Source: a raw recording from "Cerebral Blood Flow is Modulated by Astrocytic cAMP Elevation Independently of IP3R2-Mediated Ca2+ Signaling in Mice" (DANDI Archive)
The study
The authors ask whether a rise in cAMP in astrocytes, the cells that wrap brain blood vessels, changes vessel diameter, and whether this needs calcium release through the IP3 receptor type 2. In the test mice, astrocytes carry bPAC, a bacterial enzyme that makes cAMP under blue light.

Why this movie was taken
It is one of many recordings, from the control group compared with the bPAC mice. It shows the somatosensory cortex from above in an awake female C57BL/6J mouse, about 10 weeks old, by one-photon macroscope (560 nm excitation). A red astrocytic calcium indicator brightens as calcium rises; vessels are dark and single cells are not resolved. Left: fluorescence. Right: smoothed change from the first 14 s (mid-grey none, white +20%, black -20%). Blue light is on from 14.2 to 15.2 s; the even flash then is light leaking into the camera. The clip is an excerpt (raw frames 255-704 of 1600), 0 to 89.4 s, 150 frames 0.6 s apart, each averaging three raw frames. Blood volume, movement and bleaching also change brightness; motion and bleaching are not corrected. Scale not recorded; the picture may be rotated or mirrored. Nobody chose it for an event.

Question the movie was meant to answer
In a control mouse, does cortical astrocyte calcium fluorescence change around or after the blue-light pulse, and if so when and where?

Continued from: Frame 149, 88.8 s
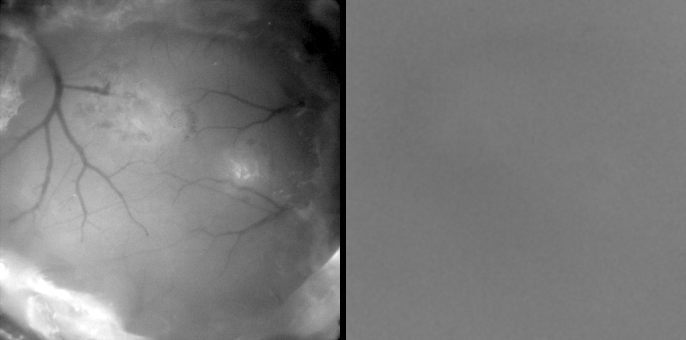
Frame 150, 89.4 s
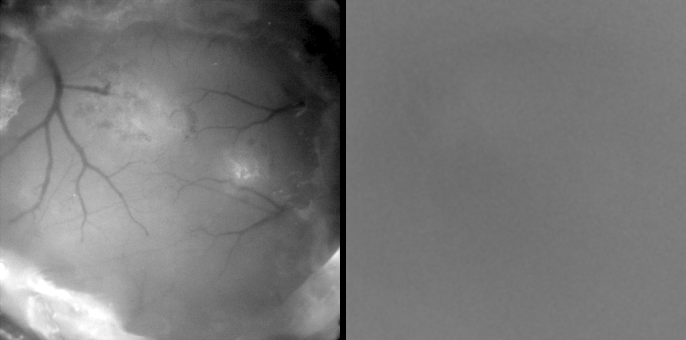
The astrocytes have all but finished recovering from that event, and the recording ends with calcium near rest. Most cortex slips from 1 to 2% below baseline to about 2%, back at the level before that event. This one small step could be the last of the calcium clearance, but it is no larger than ordinary fluctuation. The cortex between the large vessel and the larger mottled patch stays marginally lowest, without a sharp focus, and no vessel leaves a clear trace, so nothing points to a sustained calibre change.

Over the whole excerpt, this control cortex shows no large, immediate calcium response to blue light. It shows three large, brief, shared rises, the first starting 7 to 8 s after the pulse, and smaller ones near 6.6 s, before the pulse, and near 39 s. Rises before the pulse and their recurrence make spontaneous, probably arousal-linked drive the best explanation, but behaviour is not shown and a single trial cannot rule out that the pulse helped trigger the first large one. The lower final signal probably includes bleaching.

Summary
Cortical astrocytes pool widespread inputs, probably including arousal-linked noradrenaline, into IP3-driven calcium release, then restore rest by pumping calcium back into stores. Before the pulse, this control cortex already made one small shared rise, peaking at 6.6 s (a lift of 3 to 5%), and a slight lift began at 13.2 s. Blue-light leak hid calcium during the pulse. By 15.6 s only 2 to 3% remained; 1 to 2% persisted to 20.4 s and about 1% at 21.6 s.

Three large shared rises followed, none with a visible travelling front at 0.6 s sampling. The first appeared at 22.2 to 22.8 s, peaked at 27.0 s (about 11 to 20% or slightly more) and was nearly over by 30.6 s. The second began near 61 s, peaked by 63.6 to 64.8 s (5 to 12%) and ended by about 67 s. The third began near 82 s, had two crests at 83.4 and 85.8 s (about 3.5 to 7%) and was over by 88.8 s. A smaller rise peaked at 39.0 to 39.6 s (a lift of 4 to 6%). The large vessel usually paled as rises began and darkened as they faded, mostly without measurable widening. The signal ended about 2% low; the same mouse under anaesthesia drifted down similarly without events, so this is probably mostly bleaching.

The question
Yes, fluorescence changes after the pulse, but the movie answers only partly, because it cannot tie that change to blue light. The even flash at 14.4 s is leak, and the frames from 15.6 to 21.6 s show no large immediate response, though a response during the pulse would be hidden. The large rises run from about 22.2 to 30.6 s, 61.2 to 67.2 s and 81.6 to 88.8 s, with a smaller one from 37.8 to 41.4 s. They span the exposed cortex, strongest between the large vessel and the larger mottled patch, weaker on the far side and weak in both patch cores. Late onset, recurrence and a similar small rise before the pulse favour spontaneous activity, probably arousal. Three other awake control recordings in this dataset also rise both before and long after the pulse, and the same mouse under ketamine-xylazine (with a shorter pulse) shows no such rises; a bPAC recording instead surges within about 2 s of the expected pulse. However, all four awake controls do have a rise starting roughly 5 to 11 s after the pulse, so a delayed effect, such as arousal by the light, is not excluded. Blood and movement may alter the measured sizes.

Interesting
1. The three large events recur with similar layout but shrinking peaks, with smaller rises at 6.6 and 39 s. This could mean one widespread drive of varying strength, incomplete store refilling or bleaching. I am fairly confident of the recurrence, not the cause. Record pupil and locomotion with a noradrenaline sensor, block α1 receptors, and compare many no-light trials.

2. Both mottled patch cores lag in every large event (24.6 and 66.0 s), while tissue beside the larger one responds most, and the rims of both patches stay raised slightly longest after the first. The cores may hold altered tissue with static fluorescence, bordered by reactive or highly expressing astrocytes. The pattern is clear, its cause uncertain. Two-photon imaging and GFAP histology would test this.

3. The large vessel pales near 5.4, 38.4, 61.8 and 82.8 s, as tissue rises begin, then absorbs up to about a tenth more light, darkening at 84.0 to 84.6 s just as the tissue signal sags between two crests. Its width hardly changes except for brief apparent narrowing during sideways shifts. This could be haemoglobin leaving and refilling the vessel with arousal, as running does in large draining veins (PMC11931294), which would also distort the calcium signal. My confidence in the sequence is fair, in the cause low, since focus could mimic it. Simultaneous reflectance imaging of oxygenated and deoxygenated haemoglobin, a calcium-insensitive red reporter and a plasma dye would test it.

